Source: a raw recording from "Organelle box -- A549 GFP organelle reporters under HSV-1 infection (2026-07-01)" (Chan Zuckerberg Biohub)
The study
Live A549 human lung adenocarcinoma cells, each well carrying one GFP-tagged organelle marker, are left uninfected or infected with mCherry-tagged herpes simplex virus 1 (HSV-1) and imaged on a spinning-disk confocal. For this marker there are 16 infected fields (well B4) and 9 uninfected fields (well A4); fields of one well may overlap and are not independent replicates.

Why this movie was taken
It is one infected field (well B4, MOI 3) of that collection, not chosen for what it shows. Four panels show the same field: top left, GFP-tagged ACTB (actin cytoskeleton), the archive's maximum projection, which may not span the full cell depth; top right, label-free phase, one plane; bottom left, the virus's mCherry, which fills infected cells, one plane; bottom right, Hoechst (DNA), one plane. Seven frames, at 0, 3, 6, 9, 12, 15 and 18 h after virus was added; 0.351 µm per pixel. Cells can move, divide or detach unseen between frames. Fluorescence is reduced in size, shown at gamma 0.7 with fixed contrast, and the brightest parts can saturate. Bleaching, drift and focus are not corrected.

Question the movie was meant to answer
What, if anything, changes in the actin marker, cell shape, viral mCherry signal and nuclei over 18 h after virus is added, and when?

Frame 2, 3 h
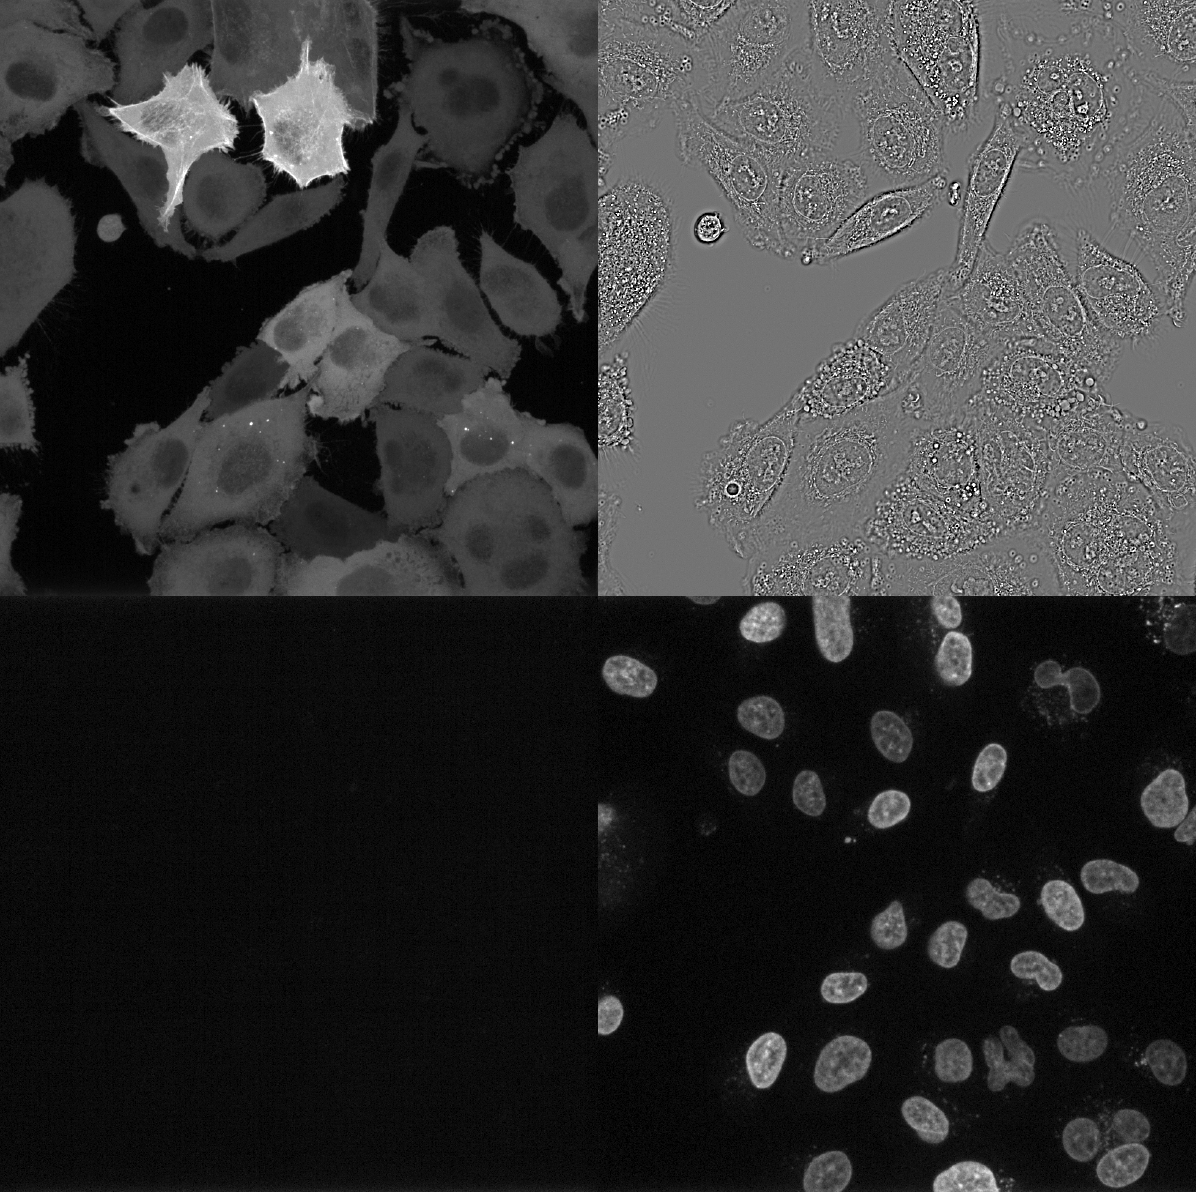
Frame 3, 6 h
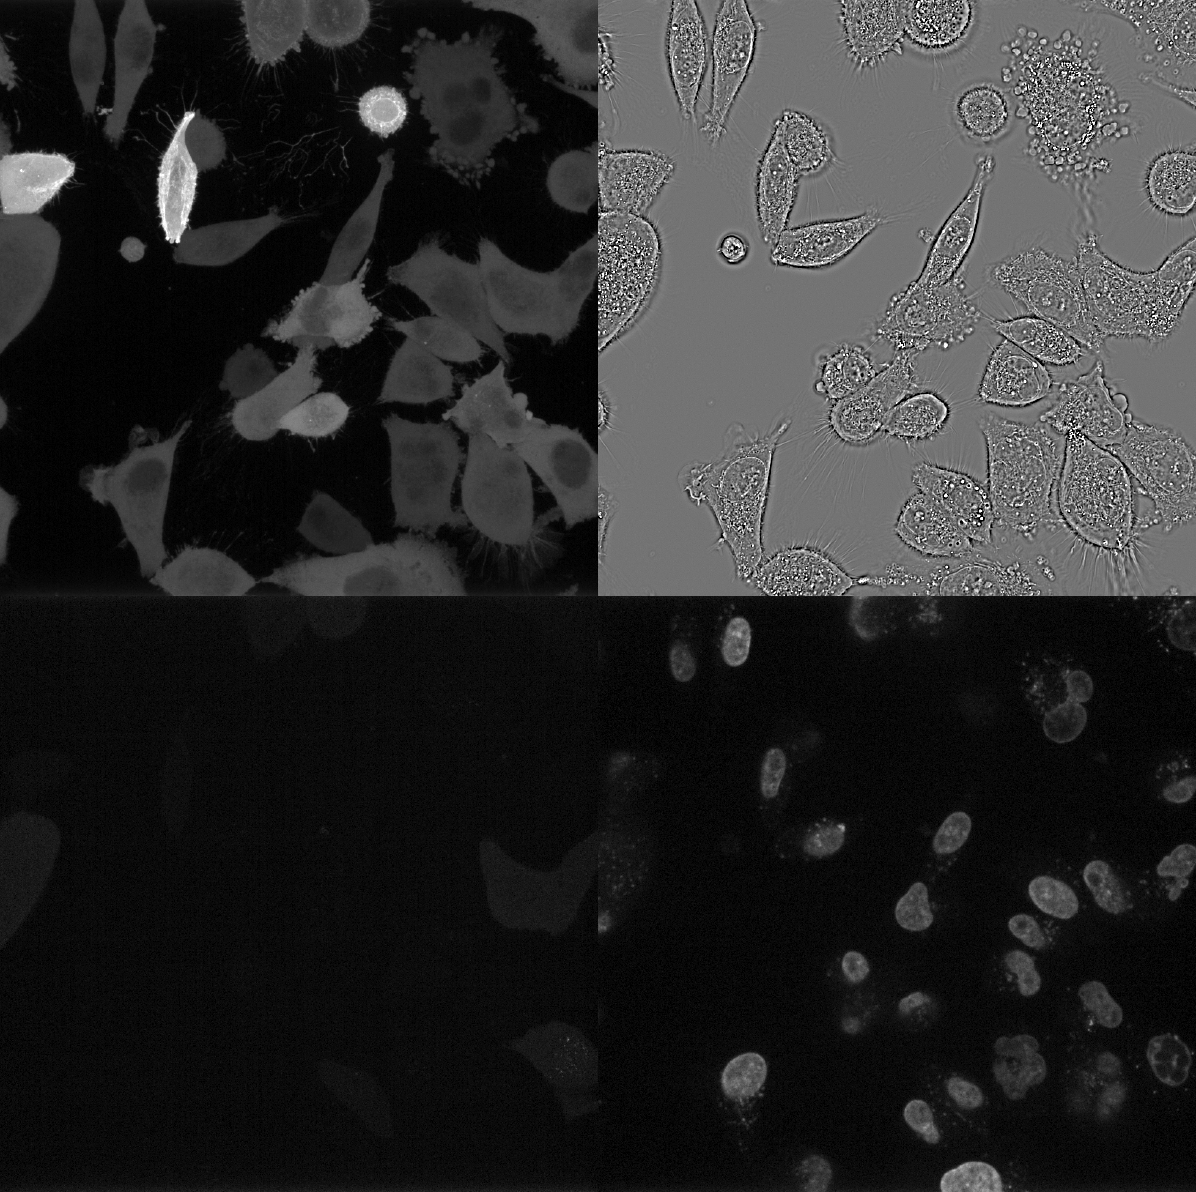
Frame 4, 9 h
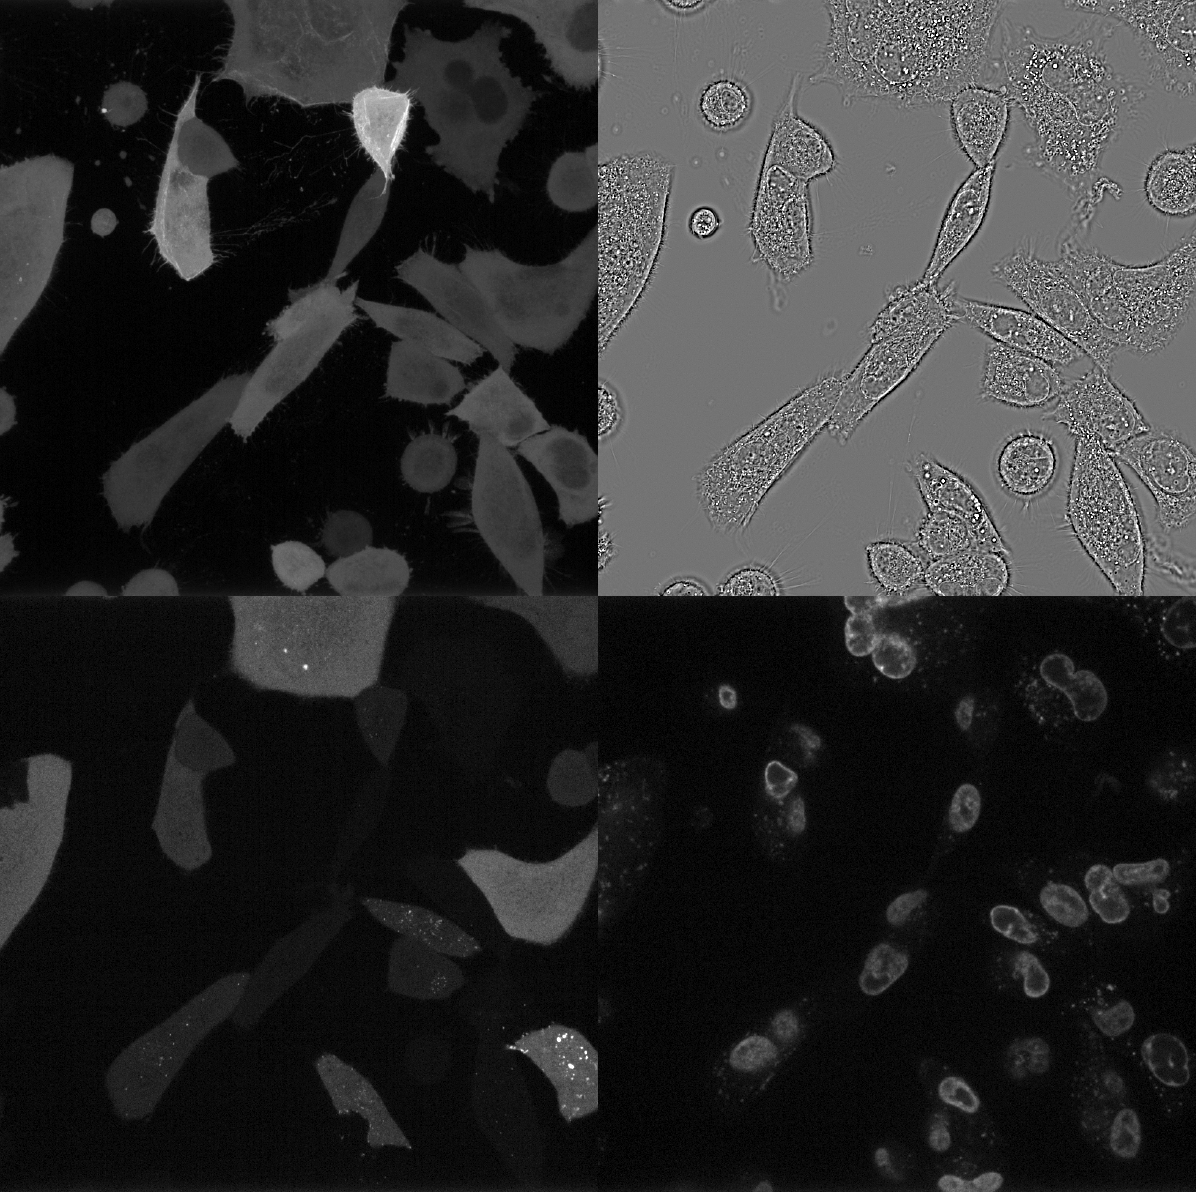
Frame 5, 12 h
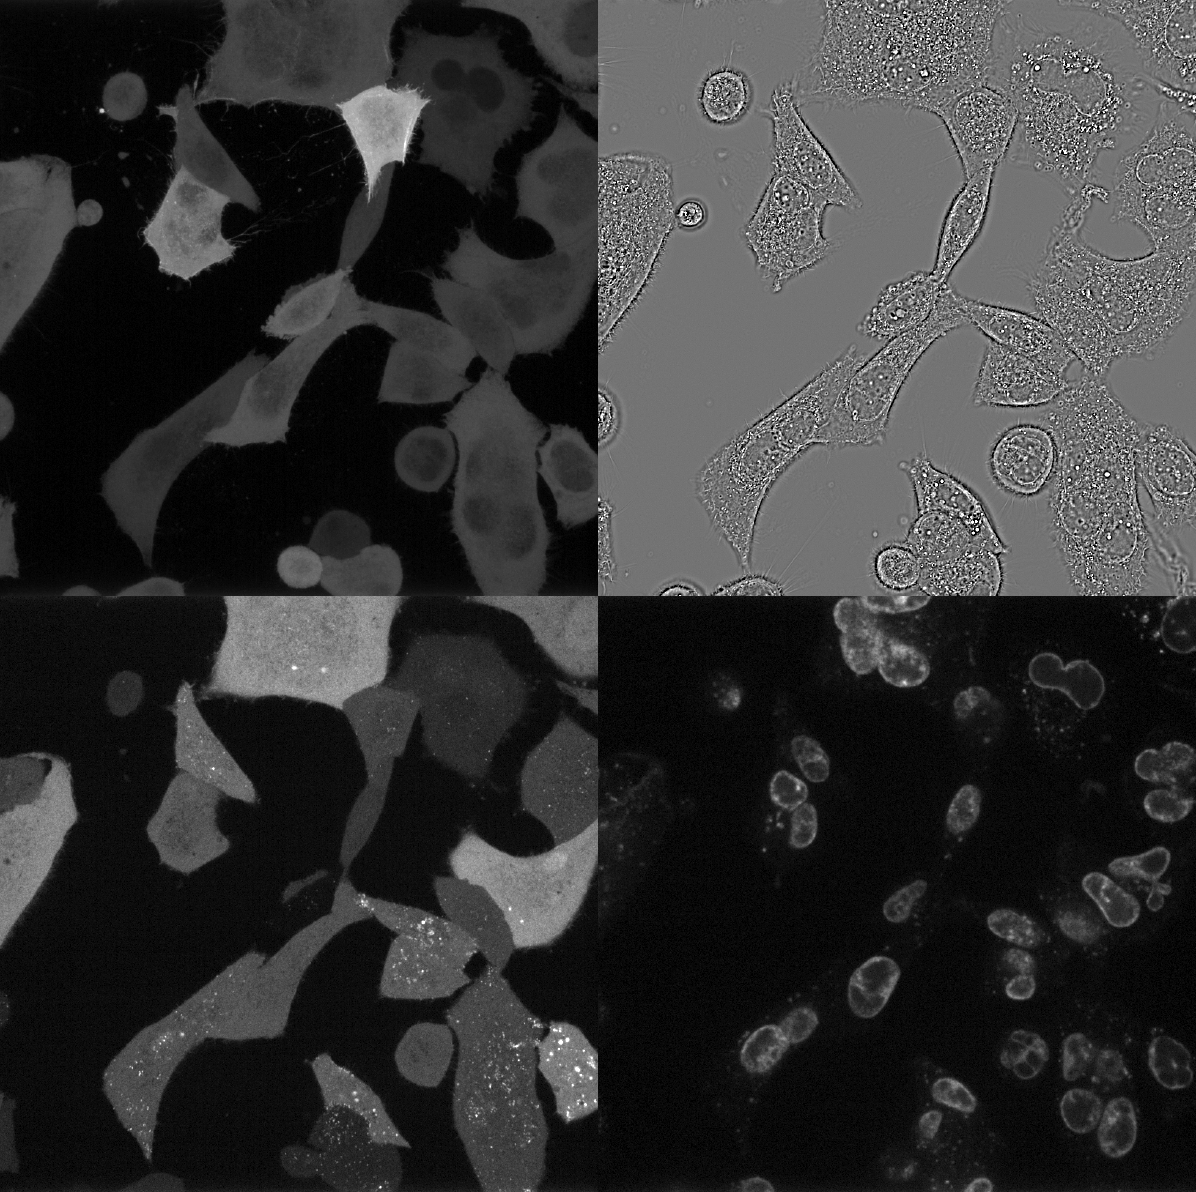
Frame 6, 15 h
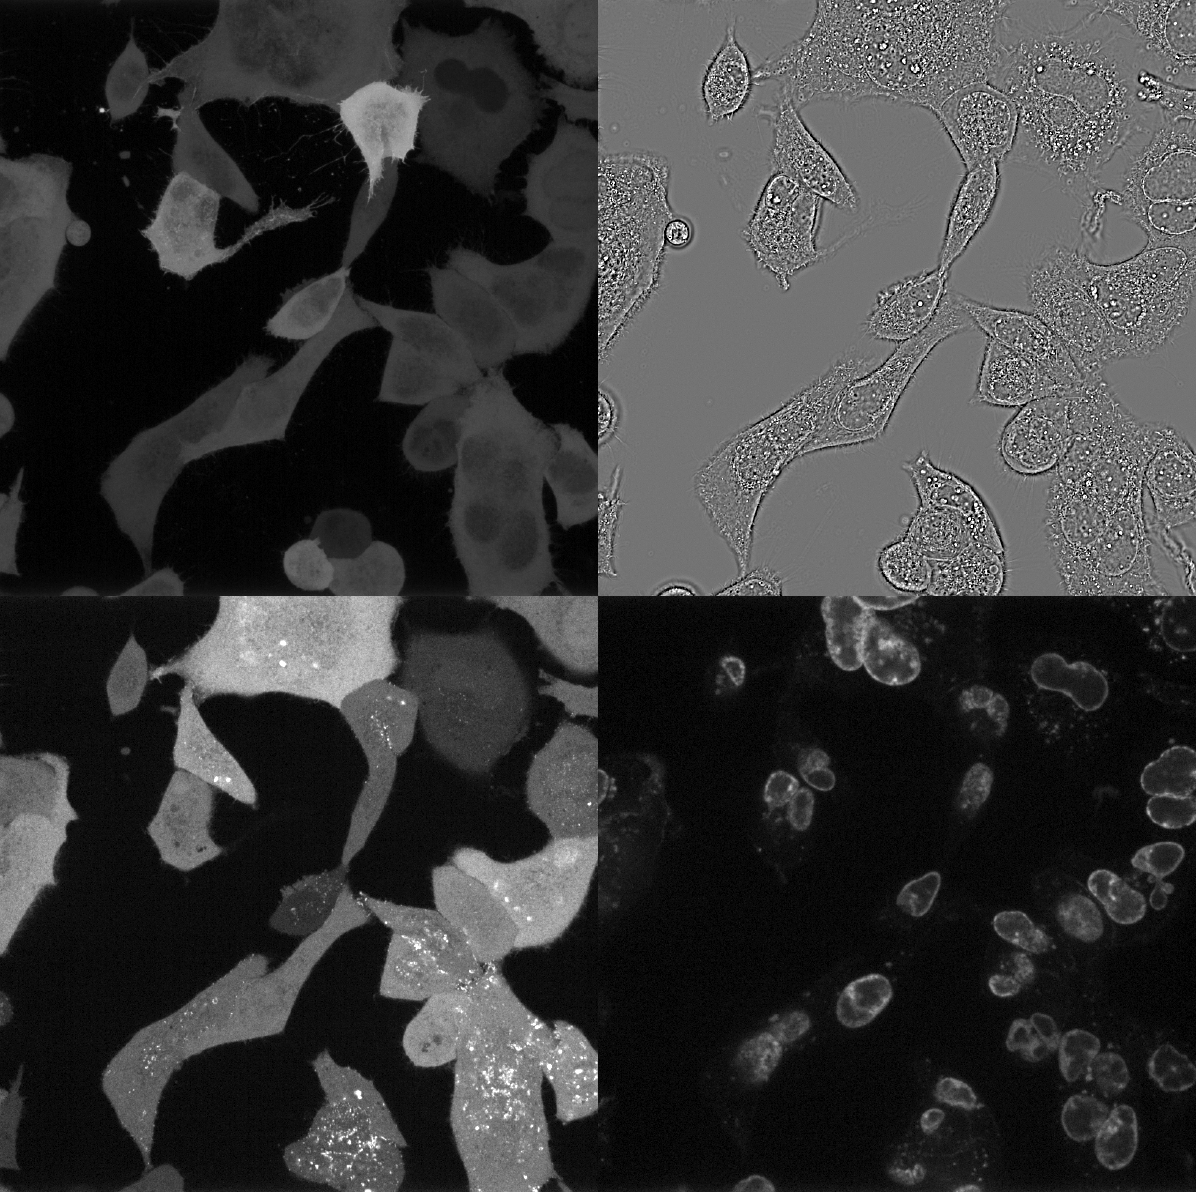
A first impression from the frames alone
Cells retract before most show viral reporter, then some respread as reporter rises. Seen: margins draw in by 3 h with no mCherry above background. By 6 h cover is down to about 42% while only a handful of cells are weakly mCherry-positive. From 9 h individual cells respread and extend processes as mCherry climbs. Established: HSV-1 cells are usually described as rounding as infection progresses, and uninfected fields here kept spreading. Inference: an entry-linked, immediate-early or inoculum-driven contraction is partly released later, so it is not simply late cytopathic effect. Reporter lag could hide early gene expression, and only one infected well was imaged.

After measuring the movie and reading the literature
Infected cells shrink early; a few respread
In the one well given herpes simplex virus, lung cancer cells pulled in sharply over the first 6 to 9 hours, mostly before the virus's red reporter could be seen in them, and a small minority later flattened out again, while cells in the uninfected well kept spreading.

No virus-free or UV-inactivated control, second infected well or finer time series exists, so the cause is untested. What follows describes four infected fields of one well and three uninfected fields of another.

A549 cells given HSV-1 lose nearly half of their footprint early. In the main field cover falls from 75.6% to 41.8% at 6 h and 40.2% at 9 h; phase texture agrees and retraction fibres mark former margins. All 4 infected fields do this, while 3 of 3 uninfected fields fill in to 90-99%. At 3 h none of 39 interior objects is mCherry-positive, and at 6 h 63 of 74 are still negative. Objects in contact are imperfectly split, but retraction clearly precedes detectable reporter in most cells. "By 3 h" is too strong: 2 of 4 fields clearly shrink by then.

Nuclei change early too: Hoechst at 3 h is 0.65-0.76 of start in 4 of 4 infected fields against 0.90-0.94 in controls, although focus may contribute. The latest-contracting field has the slowest mCherry, which favours an infection clock over an inoculum effect, but that is an ordering of four. A tile-level test found no link between early loss and later mCherry.

Respreading is much weaker. Cover recovers by about 7 points in two fields, little in one and not in the fourth. Of 80 guarded track intervals between 6 and 12 h, 19 grew by more than a fifth and 16 shrank comparably; median change was nil. On viewing, about 12 of the 19 are clean single cells going from round to flat or elongated, none of them in the main movie; 6 are tracking errors. In the main movie the examples are by eye, and the largest may be fusion. Growth correlates modestly with mCherry at 6-9 h, but more strongly with being small, and the link fades and reverses by 15-18 h.

The projection could hide thin margins, but it does not produce the loss: single-plane phase shows it and controls were imaged alike. Three-hour gaps could hide faster cycles or mitotic rounding.

I conclude that contraction is infection-linked (75%) and precedes the reporter; that a few cells truly re-enlarge (85%); and that a release phase tied to reporter rise is unproven (20%). Mechanism is inference.

The nearest paper opened is on vaccinia, where F11 drives contraction by about 4 h followed by respreading (PMC5425256). For HSV-1, PMC6249643 reports CPE from 8-10 h without sampling earlier and PMC13431605 a biphasic F-actin response. What is left as new is timing relative to a reporter, in one well.

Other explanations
1. Inoculum or well effect: about 20%. For: one infected well, control not stated to be mock-treated, tile test null. Against: maximal loss is delayed to 3-6 or 6-9 h and differs between fields of one well, in the same order as mCherry. Not excluded.
2. Entry signalling without gene expression: about 10% as main cause. Against: at 3 h only 2 of 4 fields clearly shrank.
3. Ordinary HSV cytopathic rounding seen early because the reporter lags: about 50%, overlapping the best explanation. It accounts for contraction, not for the roughly 12/80 clean re-enlargements.
4. Respreading as ordinary shape fluctuation, regression to the mean, merging or fusion rather than a phase: about 70%. For: 19 grew but 16 shrank of 80, medians 1.02 and 1.00, growth depends on starting area, 6 of 19 growing tracks were segmentation errors. Against: round balls become flat or elongated with sharp corners (a check tracks 4, 9, 13, 15, 19).
5. Bleaching, focus, drift, display: about 2% for the cover loss (phase channel, fibres, matched controls). Focus could contribute to Hoechst dimming. Phase registration failed before 9 h.

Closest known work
NEAREST: PMC5425256 (opened, passages): vaccinia makes HeLa cells contract, maximal at about 3 h 40 min, then respread; contraction needs viral F11 through RhoC-ROCK. Same: early contraction, later respreading. Differs: poxvirus, known effector, respreading is the population course there but only about 12/80 track intervals here.
PMC6249643 (opened, passages): HSV-1-GFP in HeLa, MOI 10, imaged at 0 and 8-16 h, CPE from 8-10 h; no sampling between 0 and 8 h.
PMC13431605 (opened, passages): HSV-1 biphasic F-actin, up at 6 h, depleted at 12-24 h, US3 implicated; bulk flow cytometry, no cell area.
PMC8500954 (opened, passages): HSV-1 raises active RhoA and stress fibres in trabecular meshwork cells; no time-lapse.
PMC5850386 (opened, passages): review of alphaherpesvirus cytoskeleton effects; no contract-then-respread passage in what I read.
PMC5676043 (opened, passages): HSV-1 live single cells, reporter tracks ICP4; no shape time course in passages read.
PMC8310316 (opened, passages) and PMC2882321 (opened): nothing on early shape in passages read.
LEFT AS NEW: timing of HSV-1 contraction relative to reporter in A549, and a few re-enlarging cells, in one well.

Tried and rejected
Tile-level early loss against later mCherry: null. Pooled growth-mCherry correlation at 9-12 h (0.37, p=0.003) fell to 0.23 (p=0.08) stratified and 0.20 (p=0.2) guarded; per-field values in guarded tracks are mixed: B14 -0.50, B6 0.64, B0 -0.23, B3 0.46. Six of 19 growing tracks rejected on viewing. First attempt at per-object reporter counts failed on a frame with no interior objects, fixed in a check. Area per nucleus rejected as counts are unreliable when Hoechst dims. Hoechst rim/centre ratio too noisy; loss of GFP nuclear exclusion (0.67 to 0.91 by 6 h) not pursued because rounding alone raises it in a maximum projection.

